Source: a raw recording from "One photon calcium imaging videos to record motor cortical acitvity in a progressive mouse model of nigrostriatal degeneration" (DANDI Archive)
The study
The authors image the primary motor cortex (M1) repeatedly at several ages in MitoPark mice, which gradually lose nigrostriatal dopamine neurons, and in control mice, during a reach-to-grasp task.

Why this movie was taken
It is one of many recordings in that longitudinal collection, not chosen for what it shows. MitoPark mouse ncb2696, 14-week age point (the raw session name says 15w), freely moving; reach times are not given. Excitatory neurons, listed as layer 5 corticospinal cells, express GCaMP6f (brighter when calcium rises as a neuron fires). A head-mounted one-photon microscope views M1 from the side through a prism lens. Left: fluorescence with out-of-focus glow; any blood vessels look dark. Right: same field, local change from baseline (dF/F minus a 25 px blur, which removes field-wide changes; each pixel zeroed at its 25th percentile; -0.6% black to +7.9% white). Vessel edges can also show there with motion or width changes. Recorded at 20 Hz; 7 raw frames averaged per frame (0.35 s), so fast events are blurred. This is a 59.45 s excerpt (171 frames) of a longer recording, with no motion or bleaching correction applied. Scale not recorded; view may be rotated or mirrored.

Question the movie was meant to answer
How are M1 corticospinal neurons active during a reach-to-grasp session at this age in this mouse model, for comparison with other ages and controls?

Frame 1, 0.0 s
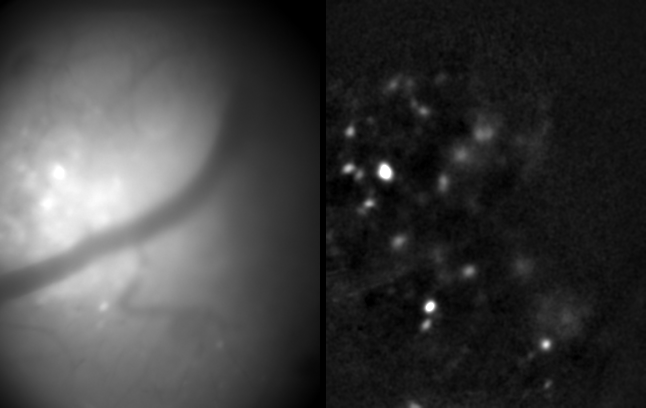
The system is the output layer of primary motor cortex in a freely moving MitoPark mouse: excitatory neurons, listed as layer 5 corticospinal cells, whose axons carry motor commands to the spinal cord. When such a cell fires, voltage-gated channels admit calcium, GCaMP6f binds it and brightens, then dims over hundreds of milliseconds as calcium is cleared, so each glowing soma reports recent spiking, not single spikes. In other work, dopamine from the midbrain adjusts the excitability and plasticity of M1 and shapes its basal ganglia input; here nigrostriatal neurons are being lost, and the recording asks how corticospinal firing looks at 14 weeks.

At this moment activity is sparse and very uneven. Two neurons, one on each side of the large vessel that crosses the tissue, hold calcium far above their own baseline, while about a dozen others are modestly raised and the rest stay near baseline. The compact spots are probably in-focus somata; the broader, dimmer patches are probably cells deeper in the tissue. Most active cells lie in the brightly labelled tissue on one side of the vessel, though expression and focus could explain that. One frame cannot show whether these transients are rising or decaying, nor whether the mouse is reaching.

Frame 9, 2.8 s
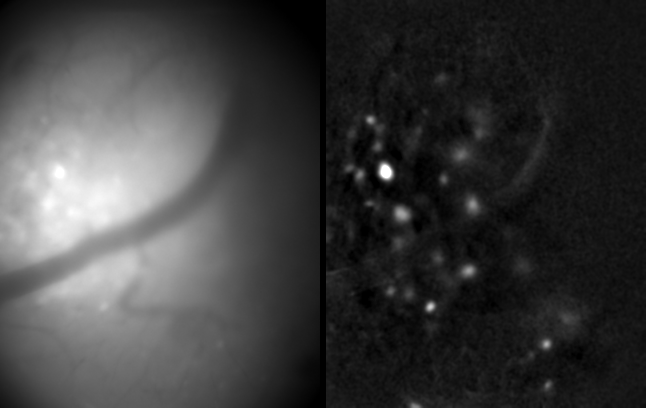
Corticospinal neurons are taking turns rather than firing as a block: as some cells' calcium falls, different ones rise. Between the brightest neuron and the large vessel, a compact cell peaks at 0.7 s and fades over the next 2 s, along with a dimmer cell just below it. Another neuron surges by 1.4 s, peaks near 1.8 s and is fading by 2.4 s. Two cells closer to the vessel then brighten by 2.4 s, one still climbing at 2.8 s. Across the vessel, a neuron that had dimmed by 1.4 to 2.1 s brightens again, so it probably fired a second bout. Such staggered activity could reflect different inputs reaching each cell, but without behaviour it cannot be tied to a reach.

The brightest neuron stays above the display ceiling, so slow changes in it are hidden. Its strong partner across the vessel still holds about two thirds of its signal after nearly 3 s, while its neighbours lose half of theirs in 1 to 2 s, so its firing is probably tapering rather than stopping abruptly. The curved band along the vessel comes and goes with its edge and is probably tissue motion or vessel width change, not neuronal calcium.

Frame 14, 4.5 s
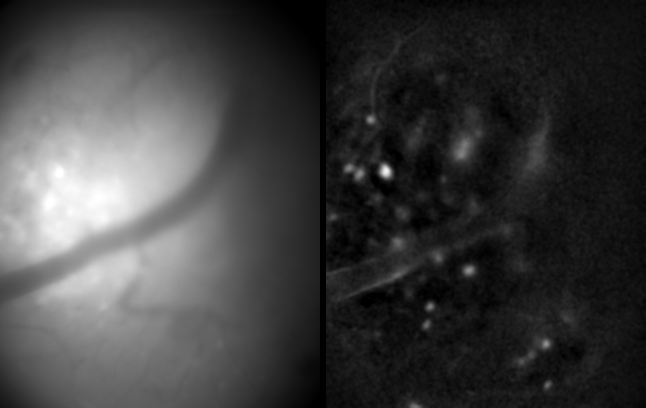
Activity keeps passing between corticospinal cells while the strongest neuron winds down. Its saturated core shrinks steadily from 2.8 to 4.5 s, so its calcium is falling even though its peak was hidden, probably because it is firing less. The two cells near the vessel that rose last time fade together over about 1.5 s, a pace that fits clearance after a bout, perhaps with some residual spiking. Others take over: a neuron beside the strongest one rises by 3.5 s and stays raised, one just below that pair peaks near 3.8 s and fades, and a broad patch, probably deeper cells, climbs to the end. Across the vessel, a cell brightens by 3.5 s as its immediate neighbour dims.

From 3.8 s, both edges of the large vessel brighten, along with a thin line far from it. Narrowing of the vessel could lighten both edges, but the distant change makes tissue movement or a focus shift also plausible; neither is spiking.

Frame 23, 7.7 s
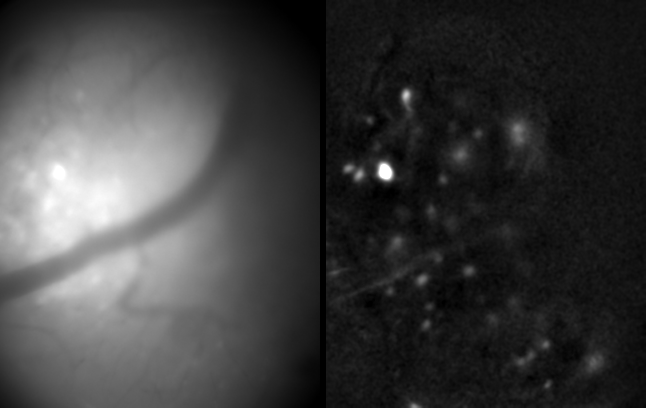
The strongest corticospinal neuron fires again, reversing the wind-down I described earlier. Its saturated core regrows by 5.2 s and stays large to 7.7 s. Calcium held this high for about 2 s needs repeated spiking, since GCaMP6f would otherwise have dimmed. Its two neighbours are not simply held up: the outer one peaks near 5.6 s, dips, and peaks again near 7.3 s, while the inner one is highest near 6.6 s, so each fires in its own bouts.

Other cells also act on their own schedules. A compact neuron beside the broad patch peaks near 5.6 s, then fades over about 2 s. A cell just across the vessel rises at 5.6 s, dims, and brightens again at 7.7 s, probably a second bout. Between 7.0 and 7.7 s a previously quiet neuron lights up strongly with a short tail, plausibly the base of a dendrite carrying calcium too. A diffuse glow near the vessel's bend also grows, probably from deeper cells, though the nearby edge may contribute.

The bright band at the vessel's bend disappears at 6.3 s and returns, while the straight edges only weaken. The vessel itself stays about 1% narrower than at the start through most of this interval, so tissue movement and slight narrowing may both contribute.

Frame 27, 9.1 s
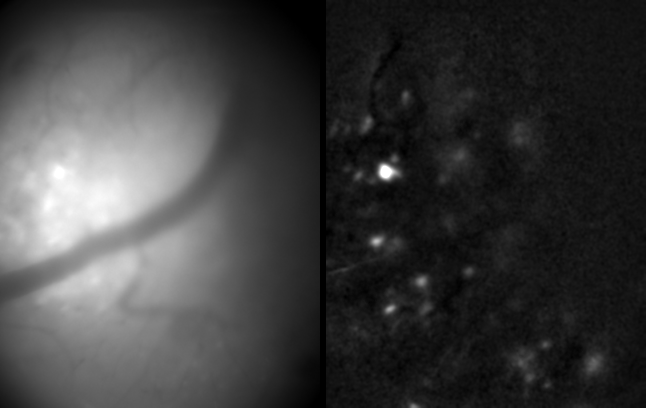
The active set of corticospinal neurons turns over again, with one group clearing calcium as another starts firing. The neuron with the short tail fades steadily from 8.0 to 9.1 s, and its tail dims along with the soma, which supports my guess that the tail is its proximal dendrite. The two neighbours of the strongest neuron also decline. That neuron stays above the display ceiling, so it is probably still spiking. A spot appears on its flank at 8.4 s and strengthens, with a second just beyond it by 8.7 s; these are probably adjacent cells being recruited, though the first could be a dendrite.

Near the vessel, one neuron rises by 8.7 s and is brighter at 9.1 s, while the cell touching it fades. Across the vessel, another appears abruptly at 9.1 s, consistent with a fresh burst.

At 8.0 s, streaks and vessel edges appear together and mostly fade by 8.7 s, which suggests brief tissue movement. A spot brightening beside a thin dark vessel at 9.1 s could be partly motion.

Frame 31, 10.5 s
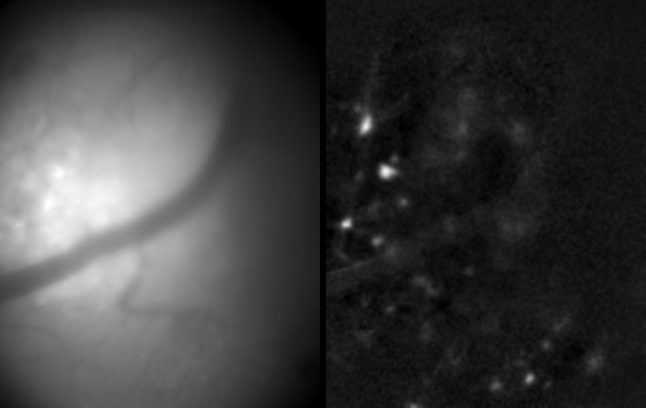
Firing shifts to new corticospinal neurons as the strongest one quiets. That cell's saturated core shrinks from 9.1 to 10.5 s, so its calcium is falling, probably because spiking has slowed. Its flank stays bright, leaving adjacent cell or dendrite equally possible.

The spot beside the thin dark vessel climbs steadily to about 10.1 s and stays bright, which makes real spiking more likely than the motion I suspected. A thin line leading away from it brightens too, but it follows the thin vessel's own edge, and the tissue makes a small lasting shift just before this. Edge motion is therefore more likely than an apical dendrite. A second neuron, closer to the large vessel, appears at 10.1 s and is brighter at 10.5 s; fine strands near it may be its neurites.

Across the vessel, two neurons active at 9.1 s decline by 10.5 s, consistent with calcium clearance after firing. Farther away, a compact cell emerges from the broad patch, peaks near 9.8 s and dims as the patch fades, while a neighbour brightens at 10.5 s.

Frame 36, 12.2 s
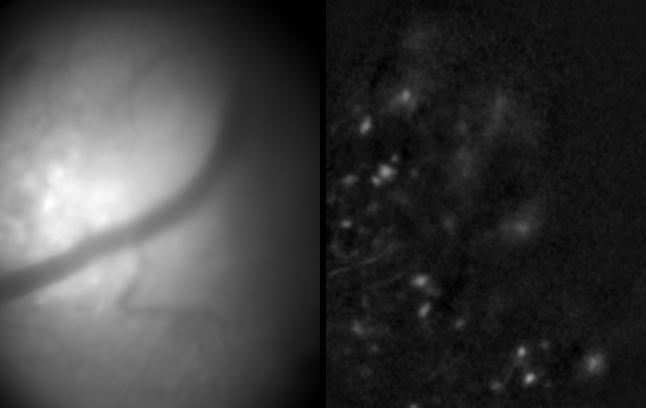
The strongest corticospinal neuron keeps clearing calcium while firing shifts to other cells, many of them across the large vessel. Its saturated core is lost and the soma dims steadily to 12.2 s, so the slowing of its firing has probably continued. The neuron beside the thin dark vessel and the one nearer the large vessel fade over the same period. Each loses half its signal in about 1.4 s. That is close to how most transients fall in this recording, so the decay alone cannot tell a sudden stop from tapering spikes.

Across the vessel, one neuron flashes at 10.8 to 11.2 s and is nearly gone by 11.5 s, while two others climb together to about 11.5 to 11.9 s; shared input is possible. Farther away, a broad cell strengthens, a compact one rises, and its neighbour dims then brightens again at 12.2 s, probably a second bout. A diffuse patch near the vessel's bend gains a compact core by 11.2 s and stays raised, probably a deeper neuron.

At 11.9 s, spots appear beside the strongest cell and near the thin vessel; the latter is the short-tailed neuron active near 8 s, firing again. Vessel edges shift at 11.5 s, so slight tissue movement may contribute.

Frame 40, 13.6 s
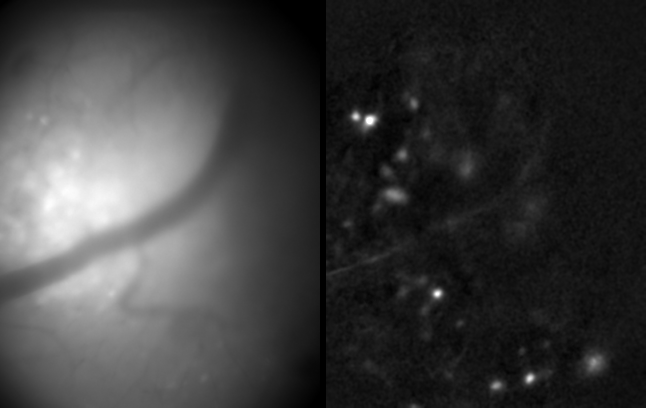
Corticospinal firing passes to a new set of neurons, most strikingly an adjacent pair beside the thin vessel in the brightly labelled tissue. One of the pair lights up by 12.9 s; the other surges at 13.3 s and passes the display ceiling at 13.6 s as the first eases slightly. A lag of one or two frames suggests related input with different burst timing. Both also stand out in the raw fluorescence, so real calcium entry is likely, although the thin vessel darkens beside them from 12.6 to 13.3 s.

Nearby, the cluster active at 12.2 s dims while an elongated source rises by 12.9 s and holds, probably through continued spiking. A diffuse patch peaks near 13.3 s, plausibly a deeper cell.

Across the large vessel, a compact neuron emerges by 12.9 s and stays bright as its two neighbours fade. Farther away, one cell strengthens, another joins it, and a third declines. The line along the large vessel at 13.6 s is probably edge movement.

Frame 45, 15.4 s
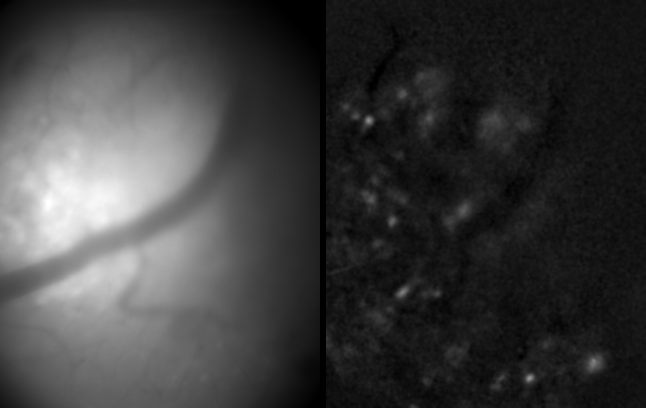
The corticospinal pair beside the thin vessel stops firing strongly and clears its calcium, while weaker activity spreads to other cells. The brighter partner drops below the display ceiling and dims steadily to 15.4 s. That pace fits GCaMP6f decay after a burst, perhaps with some residual spiking. The elongated source, steady until 13.6 s, also fades continuously from 14.0 s, and the diffuse patch that peaked near 13.3 s is gone by 15.0 s.

Near the large vessel, an elongated source appears abruptly at 15.0 s. It is still bright at 15.4 s while the vessel edge beside it darkens, so firing is more likely than motion; it could be two adjacent cells. Toward the vessel's bend, broad patches grow from 14.3 s, probably blurred signal from deeper neurons or neuropil.

Across the vessel, the compact neuron fades as a nearby cell rises to a peak near 15.0 s. Farther away, the broad cell stays raised, probably through continued spiking. The thin vessel's dark trace at 15.4 s probably reflects movement or a width change.

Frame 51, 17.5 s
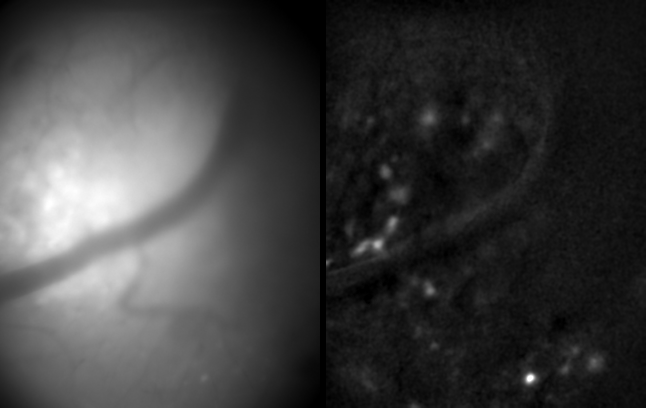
Corticospinal firing moves stepwise into the brightly labelled tissue, ending in a tight cluster beside the large vessel. The neuron that was strongest at the start, nearly at baseline by 15.4 s, fires again: it rises at 16.1 s, peaks near 16.4 s at about half the display range and declines, so this is probably a much weaker bout than its first. A neighbour rises from 16.8 s and holds. The cluster lights up abruptly at 17.1 s, and by 17.5 s its brightest part has shifted while another spot strengthens alongside. This probably reflects several adjacent cells bursting at slightly different times, though a bright neurite could link some spots. The cluster precedes the clear vessel-edge brightening at 17.5 s, so motion alone is unlikely to explain it.

Far across the vessel, the compact neuron climbs to the display ceiling by 16.4 s and stays there, also standing out in the raw fluorescence. Holding calcium that high for about a second suggests repeated spiking.

The elongated source I favoured as firing stretches along the vessel edge at 15.7 s, then fades, so movement may have contributed more than I judged. The thin vessel's dark trace disappears by 17.5 s, again suggesting movement or a width change.

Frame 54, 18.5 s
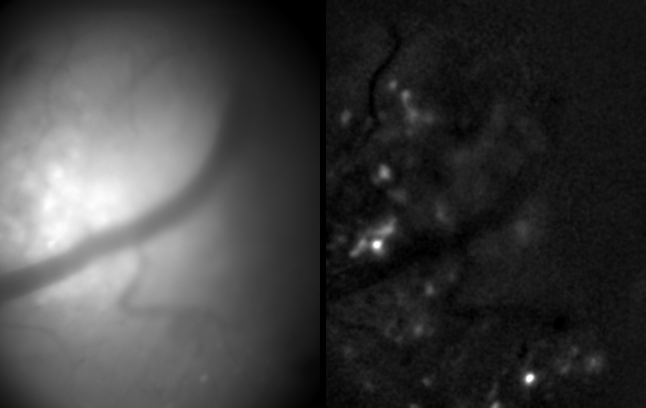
One corticospinal neuron now dominates the cluster beside the large vessel. Its soma reaches the display ceiling by 17.8 to 18.2 s and holds there at 18.5 s, which suggests continued spiking. The elongated sources beside it stay raised, and one extends into a band along the soma by 18.5 s. They could be neighbouring cells or the neuron's own dendrites. The vessel edge changes from bright to dark while the soma stays bright, which strengthens the case for real calcium entry.

Elsewhere, the neuron that was strongest at the start recovers from its recent dip to a second modest peak near 18.2 s while its neighbour fades, so it probably keeps firing in short bouts. A broad source near the thin vessel gives way to two spots, then a chain by 18.5 s, probably several cells but perhaps partly movement. Just across the large vessel, one neuron peaks near 17.8 s and clears. The far compact neuron remains at the ceiling, about 2 s in all, so it is probably still firing.

The large vessel, its side branch and the thin vessel darken together by 18.5 s. The vessel edges stay sharp, so loss of focus is an unlikely cause; tissue movement or shared dilation could explain it.

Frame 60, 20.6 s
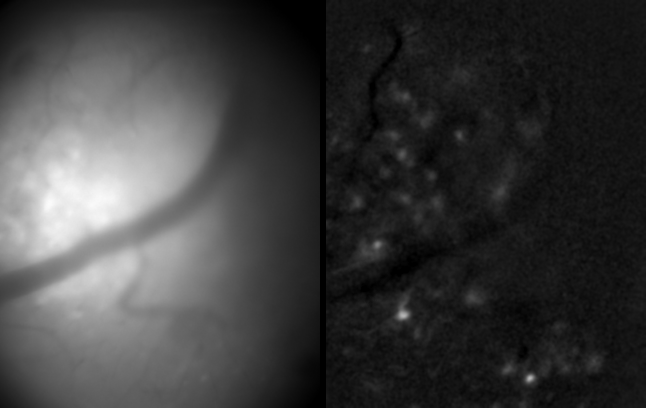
Corticospinal activity disperses: the dominant neuron beside the large vessel winds down while many cells in the brightly labelled tissue carry weaker calcium signals. Its soma dims from 18.9 s and levels off near 20.3 to 20.6 s. It loses half its signal in about 1.75 s, toward the slow end of transients in this recording, so some residual spiking is possible but not required. The elongated sources beside it fade too, leaving neighbour or dendrite unresolved.

Nearby, an elongated source along the vessel brightens at 18.9 s, holds to 20.3 s, then dims; it appears as the vessel edge darkens beside it, so edge movement may contribute. A compact cell deeper in this tissue appears at 19.9 s and is already fading by 20.6 s, as after a short burst. Just across the vessel, another neuron lights up abruptly at 20.6 s with a short process, possibly its proximal dendrite. The far compact neuron finally weakens over about the last second, after more than 3 s near the ceiling, as a neighbour emerges at 20.6 s.

The large vessel and its branch darken sharply at 18.9 s and largely recover by 20.6 s. The vessel looks about 2% wider, almost wholly at its edge with the bright tissue, which shifts sideways slightly at the same moment. The edges do not blur, so movement or a brief width change fits better than a focus shift.

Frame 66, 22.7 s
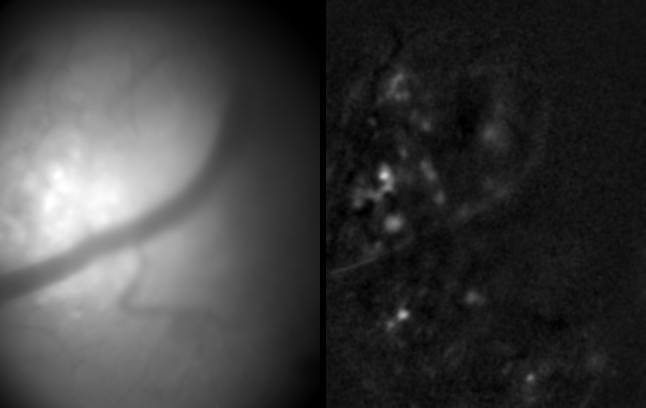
Corticospinal firing returns deep in the brightly labelled tissue as the cell with the short process clears its calcium. That cell, just across the vessel, reaches the display ceiling at 21.0 to 21.3 s, then dims. Its process fades sooner, nearly gone by 22.4 s, which fits a proximal dendrite, since thin dendrites usually clear calcium faster than somata. A spot beside it strengthens by 22.7 s, probably a neighbour.

Near the vessel, a neuron lights up at 21.7 s and decays over about a second, while the previously dominant one rises briefly near 21.0 s and then sinks. A diffuse source nearby becomes a compact, bright cell by 22.7 s. Deeper in, where the strongest neuron of the opening seconds had fallen quiet by 22.0 s, a spot appears at 22.4 s and surges at 22.7 s with a branching band. It lies at, or just beside, that neuron, so the same cell is probably firing again. Raw fluorescence brightens there too, favouring real calcium entry, with adjacent cells or neurites contributing the band.

The far compact neuron keeps fading. Streaks and edge brightening at 21.0 s suggest brief movement.

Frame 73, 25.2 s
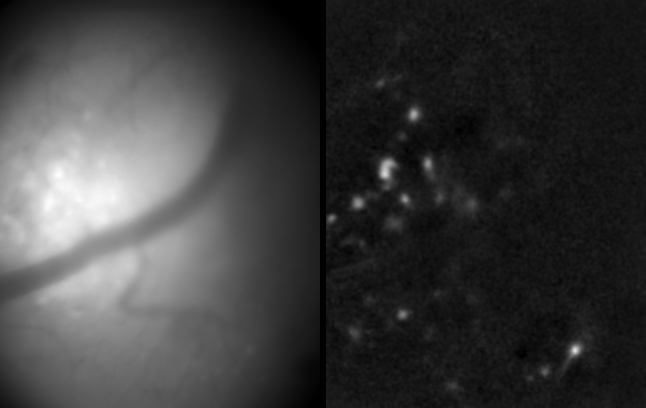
Corticospinal firing consolidates into a few strong neurons, both deep in the brightly labelled tissue and far across the vessel. The surging deep spot reaches the display ceiling by 23.8 s and stays very bright to 24.8 s, probably through repeated spiking, before dimming into a hooked shape at 25.2 s. The branching band dims while that core strengthens, and its far end later re-emerges as a compact spot. This favours separate neighbouring cells over one neuron's dendrite for at least that end.

Another neuron farther from the vessel appears at 23.1 s, peaks near 23.8 s and declines only slowly, suggesting sustained firing. Beside them, an elongated source dims by 23.8 s, then brightens to about 24.8 s, probably a second bout.

Far across the vessel, activity passes along a row: the neuron beside the fading compact one peaks near 23.8 s, then a more distant cell takes over and gains a thin tail, plausibly a dendrite. Shared input could contribute, but this sequence alone does not show that one cell drives the next.

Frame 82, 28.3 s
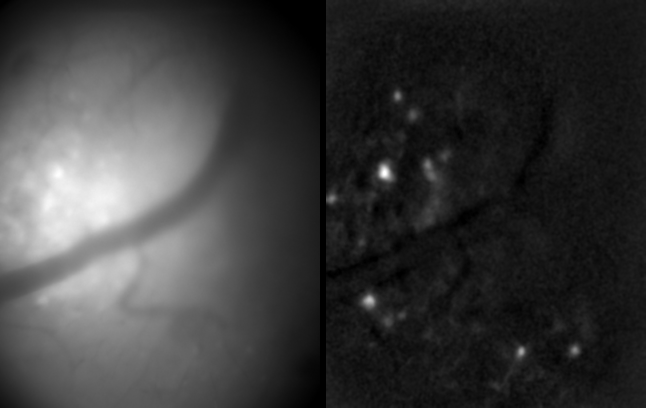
The strong deep corticospinal neuron fires again. Its hooked signal resolves into a compact soma, at the display ceiling from 25.9 to 26.6 s, which eases by 28.0 s and partly recovers at 28.3 s. The hook's arm fades as the soma surges, so it was probably a neighbouring cell, though a fast-clearing dendrite is possible.

Beside it, the elongated source brightens again as a neighbour rises from 25.9 s, peaks near 26.6 s and fades. The source then separates into two spots, suggesting at least two cells, and both dim by 28.3 s. Farther from the vessel, another neuron appears by 26.6 s, peaks near 27.3 s and declines, while several weaker cells closer to the vessel go quiet.

Across the vessel, one neuron near its edge strengthens at 28.0 s and holds. Far away, the tailed cell fades slowly as another emerges with a thin process, plausibly a dendrite.

The vessels darken together at 28.3 s, so a focus shift may contribute to the diffuse band beside the large one.

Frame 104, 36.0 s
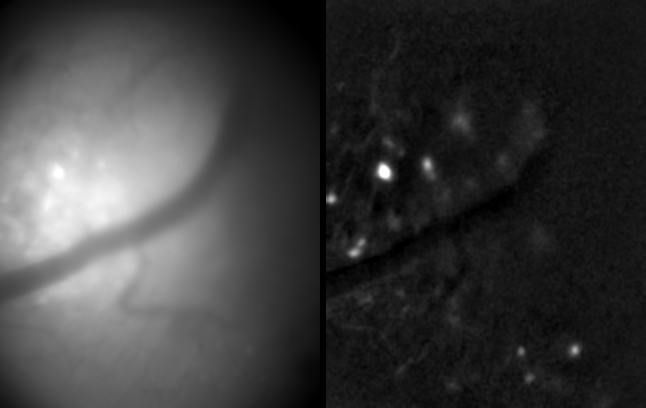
The strongest deep corticospinal neuron goes through a lull, then a long new bout. Its compact core gives way to a weaker cluster by 30.8 s, revealing probable neighbours, then surges at 32.5 s, reaches the display ceiling by 32.9 s and remains there to 36.0 s, also standing out in raw fluorescence. Repeated spiking probably sustains that calcium. A long thin line brightens above it from about 32 s, but it follows the thin vessel that showed as a dark trace earlier, so it is probably that vessel brightening through a width or position change, not the neuron's dendrite.

The paired source beside it recovers by 29.0 s and stays raised in repeated small bouts, mainly in one spot, while a blurred cell nearer the vessel peaks near 31.5 s and declines slowly.

Across the vessel, one neuron peaks near 30.4 s and winds down as another flares at 32.2 to 32.5 s and clears. Farther away, the tailed cell fires a second bout, peaking near 32.5 s. It then takes about 4.5 s to lose half its signal, against 1 to 1.5 s for most cells here, so either it tapers for unusually long or its calcium or indicator recovers slowly.

The vessel darkens at 36.0 s, so movement may contribute to the glow along its edge.

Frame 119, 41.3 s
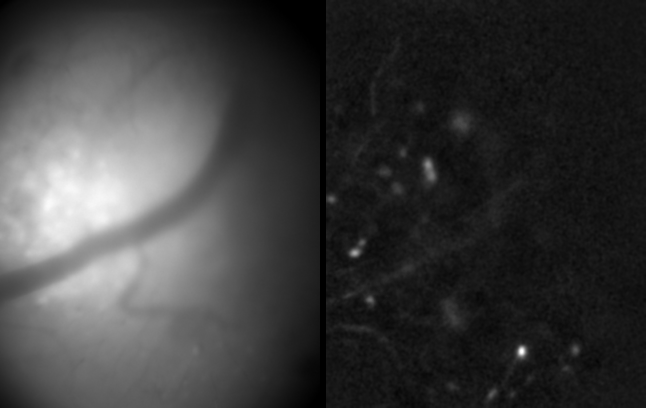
The strongest deep corticospinal neuron ends its long bout as other cells fire briefly. Its soma leaves the display ceiling by 37.8 s and sinks to about a fifth of the display range by 41.3 s, losing half its signal in about 1.8 s. That is only a little slower than its earlier decays, so firing probably stopped or tapered quickly. The curved thin line above it stays visible as the soma dims, which further supports reading it as the thin vessel rather than that cell's dendrite.

The paired source dips, then both spots strengthen and hold from 38.5 s. Their changing balance supports two separate cells. Nearer the vessel, a neuron peaks at about 38.5 s and fades. Two adjoining spots beside the vessel brighten near 36.0 s; the brighter one flares again at 37.4 s, and both brighten most strongly at 40.2 to 40.6 s, through shared input or a soma and its dendrite.

Across the vessel, one neuron rises to a peak near 38.1 s and declines. Farther away, a compact cell flares at 37.1 s, clears, and reaches the ceiling again at 41.3 s with a thin process, possibly a dendrite.

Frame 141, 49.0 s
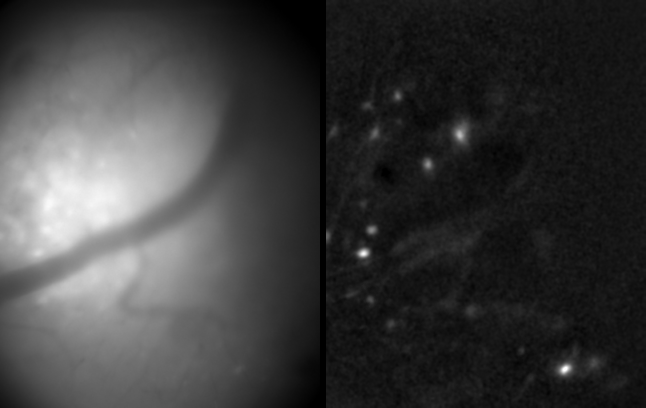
Corticospinal firing settles into a few strong cells, with close neighbours active on different schedules. Far across the vessel, the compact neuron loses most of its calcium by 43.4 s, its thin process disappearing sooner, as a fast-clearing dendrite would; it then fires another bout that peaks near 44.4 s. A neighbour climbs slowly from about 44.4 s and reaches the ceiling at 49.0 s, probably through sustained spiking, while a blurred cell beside it rises and fades.

In the brightly labelled tissue, the two adjoining spots fade together, then a cell right next to them fires strongly from 45.1 s. Another just beyond it peaks near 46.5 s. In the paired source, one spot strengthens at 45.1 s, dips and partly recovers while the other disappears, further supporting two cells. A compact neuron then flares at 49.0 s beside a diffuse patch. The strongest neuron keeps clearing and by about 46 s falls below its baseline, where it stays, so it is probably silent.

A long curved line brightens at 46.2 s, peaks near 47.2 s and fades, close in time to a compact cell near its upper end that peaks at 46.9 s; a neurite or thin vessel edge could explain it.

